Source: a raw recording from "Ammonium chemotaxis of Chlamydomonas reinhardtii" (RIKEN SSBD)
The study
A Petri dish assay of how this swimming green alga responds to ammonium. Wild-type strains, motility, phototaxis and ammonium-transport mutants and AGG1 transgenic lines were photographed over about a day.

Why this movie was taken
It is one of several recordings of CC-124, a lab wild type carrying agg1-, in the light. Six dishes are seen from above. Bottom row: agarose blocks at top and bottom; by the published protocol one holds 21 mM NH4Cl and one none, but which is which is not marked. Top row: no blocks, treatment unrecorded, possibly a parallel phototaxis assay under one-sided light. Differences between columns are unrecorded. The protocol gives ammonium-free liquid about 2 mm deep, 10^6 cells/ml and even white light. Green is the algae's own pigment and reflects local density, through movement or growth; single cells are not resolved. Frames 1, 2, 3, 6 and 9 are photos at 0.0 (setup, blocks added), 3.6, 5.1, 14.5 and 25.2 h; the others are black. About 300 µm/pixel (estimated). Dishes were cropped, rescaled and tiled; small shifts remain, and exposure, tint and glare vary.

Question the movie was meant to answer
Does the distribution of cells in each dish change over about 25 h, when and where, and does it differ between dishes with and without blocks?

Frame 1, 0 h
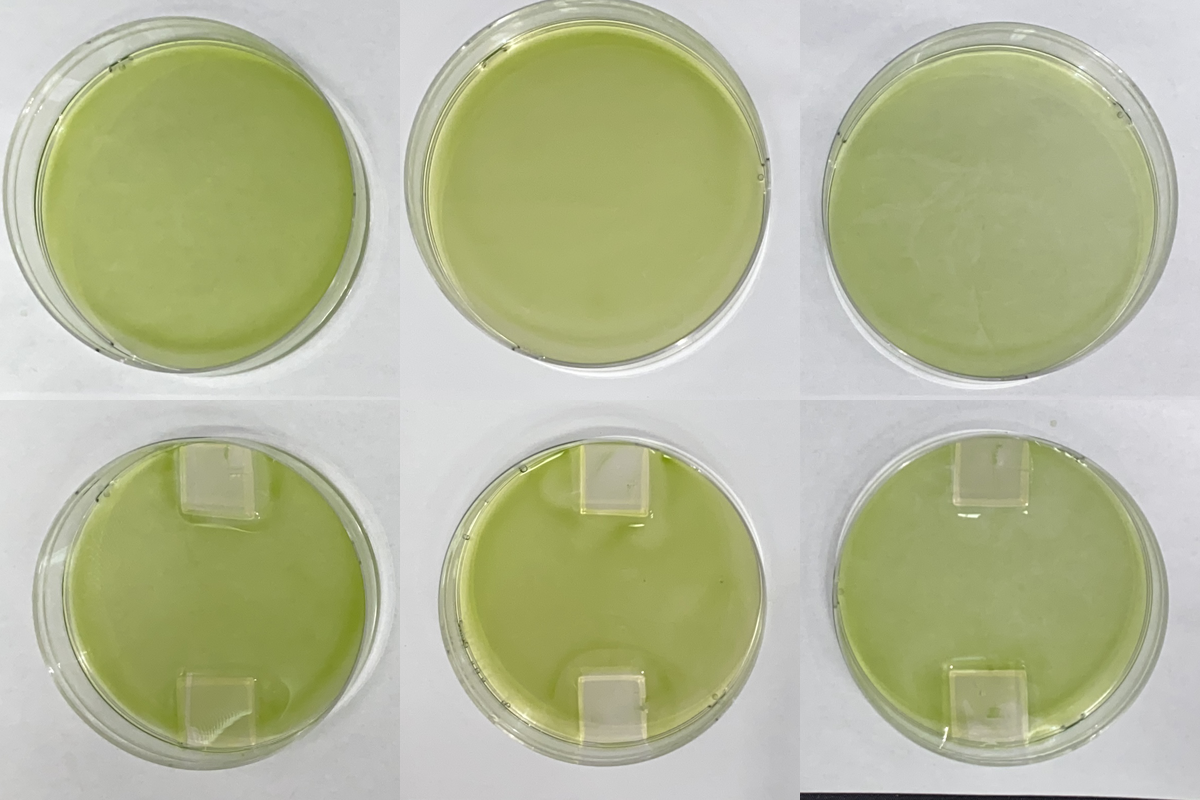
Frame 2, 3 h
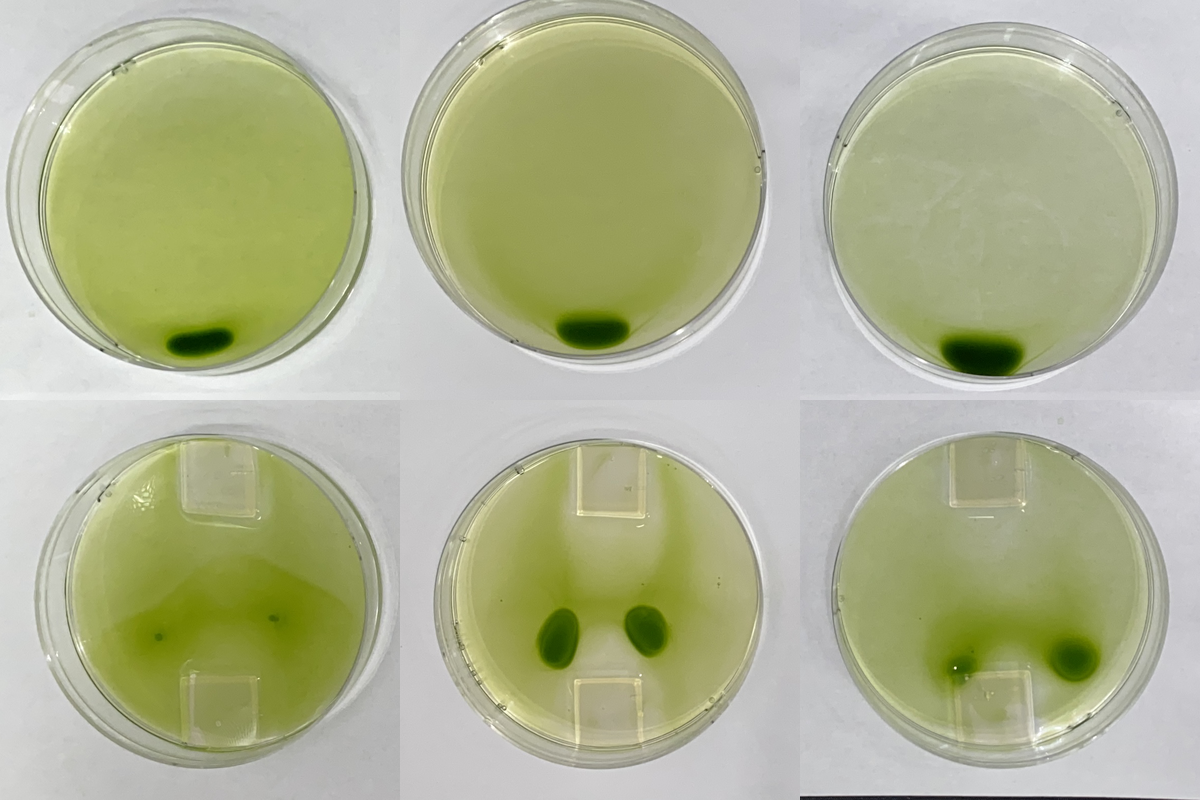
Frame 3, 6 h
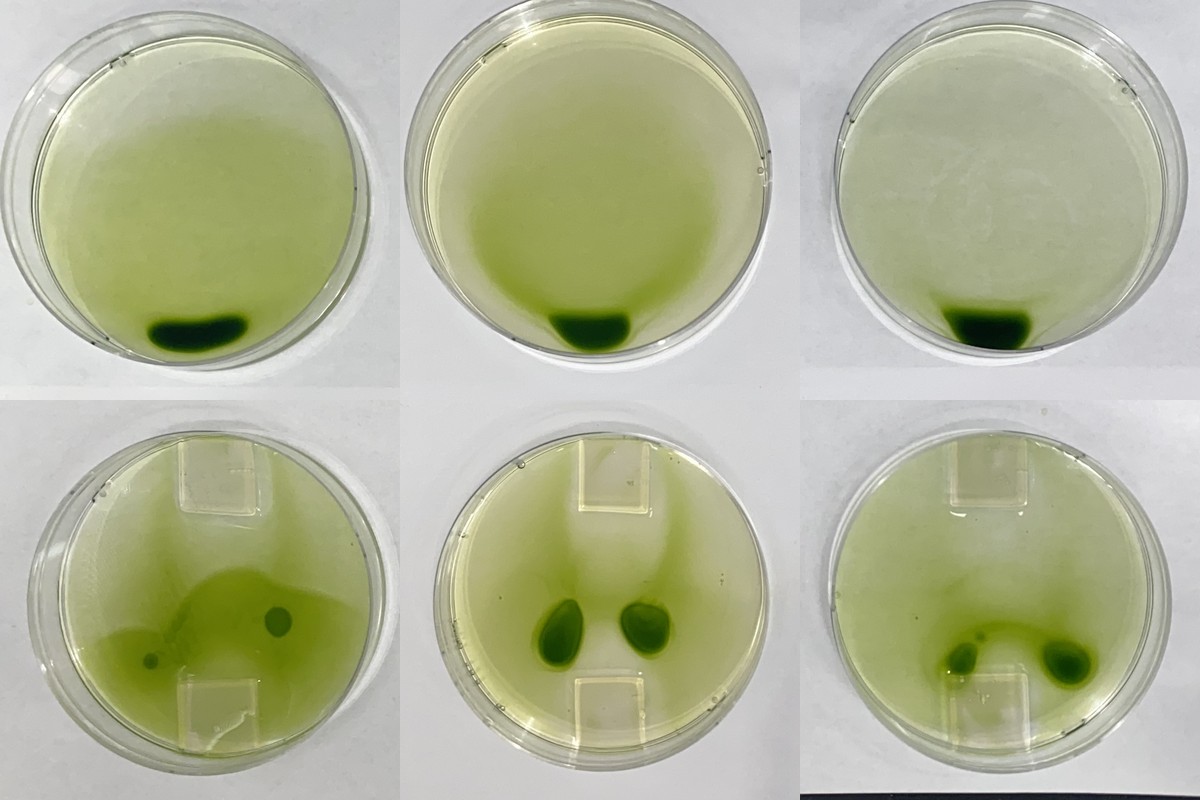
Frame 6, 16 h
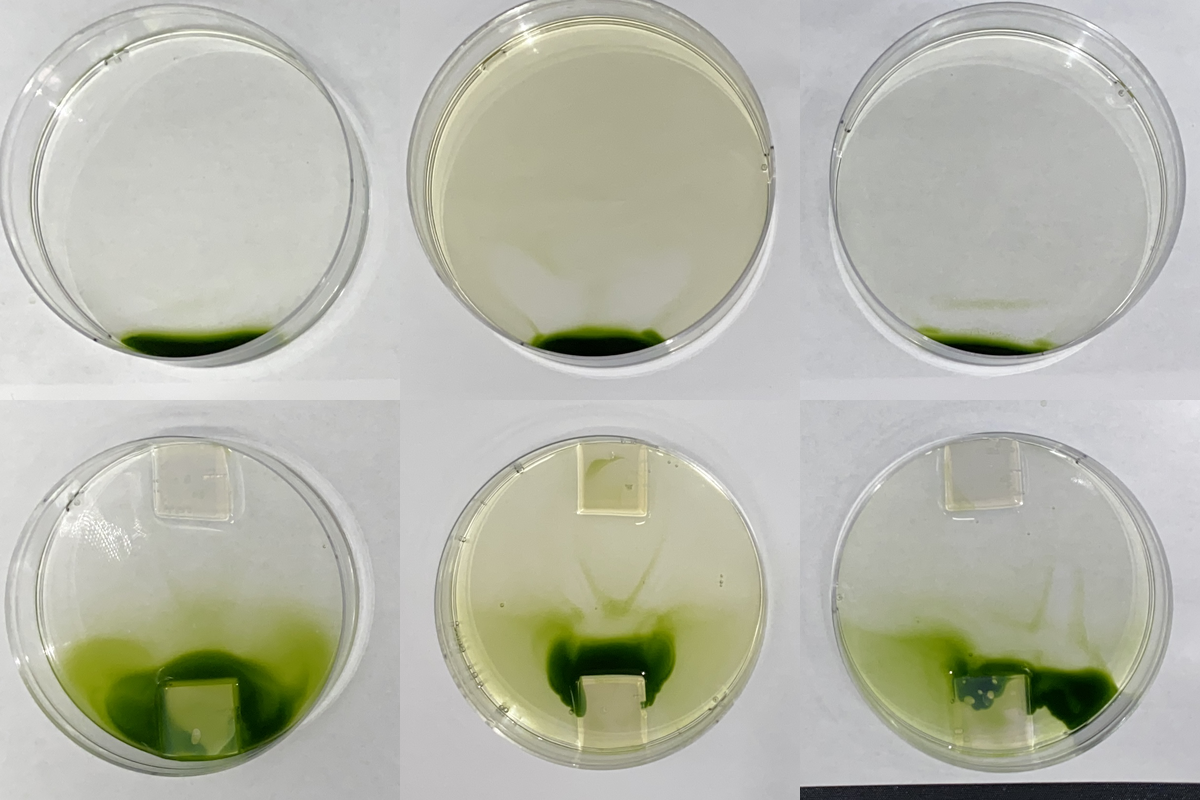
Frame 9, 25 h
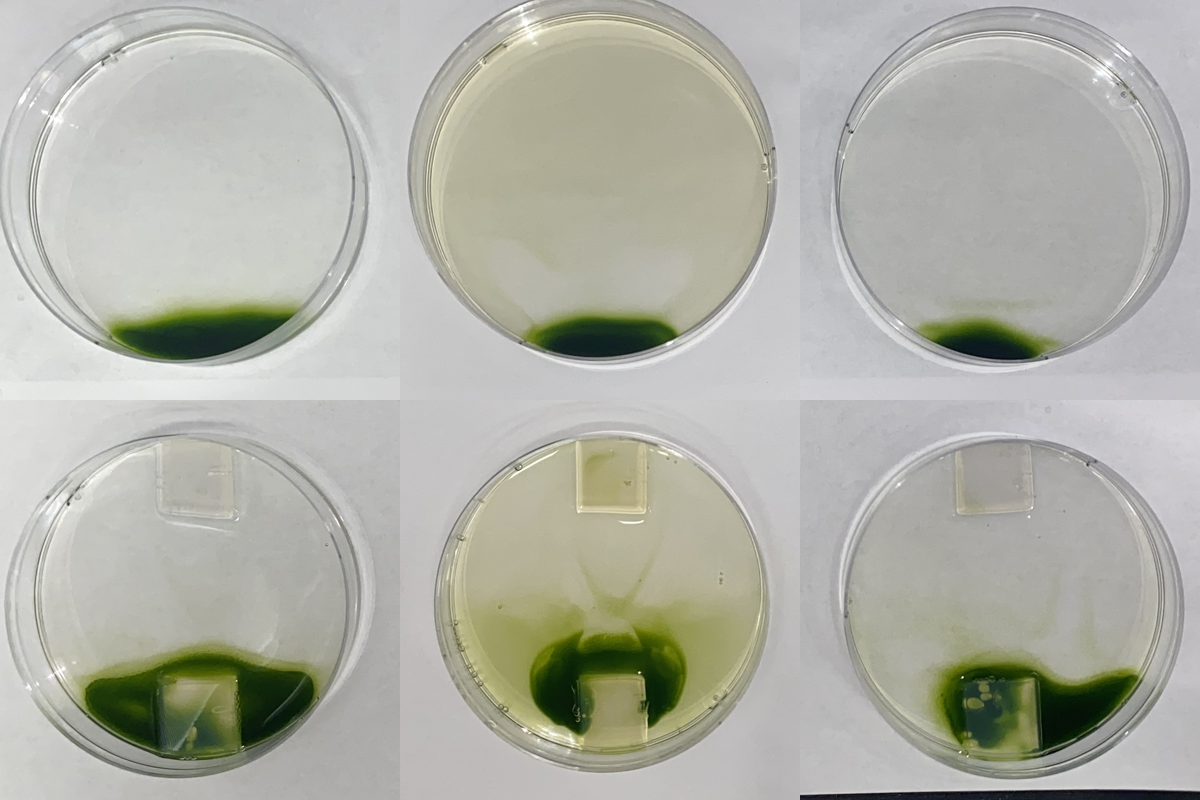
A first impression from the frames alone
The zone cells left thin at first becomes the most crowded zone. Seen: at 3.6 and 5.1 h the liquid facing the lower block is thin and the clusters stand off it. At 14.5 h a dense horseshoe fills that same zone, and it persists at 25.2 h. Between 3.6 and 5.1 h the clusters grew but barely moved, so a change of cue or cell response probably occurred in the unseen 9 h. Inference: an ammonium gradient may have needed time to become readable, a transient repellent or steep gradient near the gel may have faded, cell state may have shifted from phototaxis to chemotaxis, or dense clusters may have collapsed by flow.

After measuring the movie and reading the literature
Algae clusters wait beside, then engulf, the block
In one dish of swimming algae, liquid facing a gel block was about half as green as the liquid to its sides at 4-5 h and among the darkest in the dish by 14.5 h; one more dish of nine did much the same, and the photos cannot say whether a change in the cells or just gathering and drifting caused it.

The decisive tests (continuous filming, two blank blocks, paralysed cells) cannot be run on these files, so the cause is untested. What is seen is solid for this dish. Liquid facing the lower block is about half as dense as liquid at its sides at 3.6 and 5.1 h (0.53 and 0.60) and roughly 13 and 7 times denser at 14.5 and 25.2 h; jittering the boxes does not remove this. Two clusters flank the block early, about 5 mm from it, and grow 28% in area before any measurable approach.

It is not general. A thin front that later fills is clear in 2 of 9 block dishes: this one, and the middle dish of 9_20 at 3.1 h only. In 9_20 the filled zone empties again by 24.4 h. Clusters standing well off the block they later approach are commoner, 6 of 9.

The proposed change of cue or cell response can be neither shown nor excluded. Against it: the source paper, PMC10319813, describes this strain gathering near the dish centre and then moving as a group to the ammonium; the 9_20 middle dish approaches in 3 of 3 intervals and is caught merging just short of the block; and the unseen move here needs only about 0.3 um/s, below the authors' estimate. For it: steady drift predicts about 6 px between 3.6 and 5.1 h and the clusters moved -2.6 px, though alignment error is of similar size; and in 4 of 5 dishes where speed can be scored the approach is slower first, faster later, with 1 of 5 the reverse. A waiting or gathering phase is therefore likely; its cause is open.

A repellent gel is weakened because the opposite block, presumably without ammonium, also has a thin front here, but that is clear in 1 of 2 dishes and weaker at 5.1 h. Gel placement, flow or light may shape the front: both positive dishes are in the middle column, and a halo is visible at setup, although the facing box shows no deficit then. Plug assays can clear without motility in bacteria (PMC2857857).

The photos sum the whole depth and were cropped and rescaled; this limits the short-interval motion measurement, not the large ratios within one photo. Five snapshots make any course look abrupt. Which block holds ammonium is inferred.

The nearest paper is the source itself. What is left is the thin front in 2 of 9 dishes and the slow-then-faster approach in 4 of 5, neither mentioned in the text read. The authors' 5-min time-lapses, not seen here, could settle it. Interest is low: confirmed, largely published behaviour.

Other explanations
1. Gradient needs time to become strong at the clusters. For: slow-then-faster in 4 of 5 dishes; the paper admits a non-steady gradient. Against: dye had crossed about half the dish by 3 h; clusters already lie in one half of the dish early in most dishes. As a contributor 35%, sole cause 10%.
2. Transient repellent or over-steep gradient at the ammonium gel. For: deficit 0.53-0.60 at that front. Against: the other block is thin too in this dish (clear at 3.6 h, weak at 5.1 h); no clear front in 7 of 9 dishes. The second-block test is clear in only 1 of 2 dishes, so this is weakened, not excluded. About 10%.
3. Cell-state switch, phototaxis to chemotaxis. For: CC-124 is negatively phototactic; speed-up in 4 of 5. Against: eye3-2 and ptx1 chemotax normally. No state marker exists. About 7%.
4. Gel placement, gel-driven flow, shading or bioconvection. For: setup halo, paired symmetric clusters, both fronts thin, both positive dishes in the middle column; plugs can clear without motility in bacteria. Against: no box deficit at 0 h; not general. Contributor to the thin front 40%; sole cause of the late mass 5%.
5. Growth: cannot give a 13-fold local excess while other liquid thins (doubling 14.3 h). About 1%.
6. Imaging: overhead photos sum the 2 mm depth, so a thin zone means fewer cells in the column, not at which depth. Dishes were cropped and rescaled, giving px-level misalignment that matters for the 1.5 h pause but not for a 0.53 or 13-fold ratio taken within one photo. Below 2% for the reversal. Five snapshots do make any change look abrupt.

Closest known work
PMC10319813 (opened): same assay and strain, presumably these dishes; same gather-then-approach order. Left as new: the early thin front in 2 of 9 dishes, and the slow-then-faster approach in 4 of 5.
PMC2857857 (opened): clearing or accumulation zones around gel plugs with non-motile or non-chemotactic bacteria; same caution, but bacteria in soft agar, no reversal, and blank plugs did not clear.
PMC11621555 (keyword passages only): follow-up on steering in ammonium chemotaxis; no dish-scale standoff in the passages seen.
PMC5471259 (abstract only): long-timescale phototactic accumulation; bears on the light rival.
PMC7960630 (abstract only): bacterial model where attractant-raised speed drives drift to lower attractant; a lead only.

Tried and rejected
My first reading, steady drift with no speed change, was rejected after scoring all dishes: 4 of 5 are slower first. A second early reading, that thinning at both blocks rules out ammonium repulsion, was narrowed: clear in 1 of 2 dishes, and weak at 5.1 h. Axial OD profiles show no universal standoff. Automatic rim detection failed on the left edge once cells covered it; patch alignment gave poor fits (error 0.5-0.9), so the 1.5 h pause is not measured well. Green/red ratio agreed in direction but has little range. Pigment balance is limited by saturation. In main right and 9_20 left and right the central box or the summed centroid misses a side-lying or split mass, so those dishes were not scored for speed; main left has no cluster at 3.6 h. Searches found no report of the reversal.

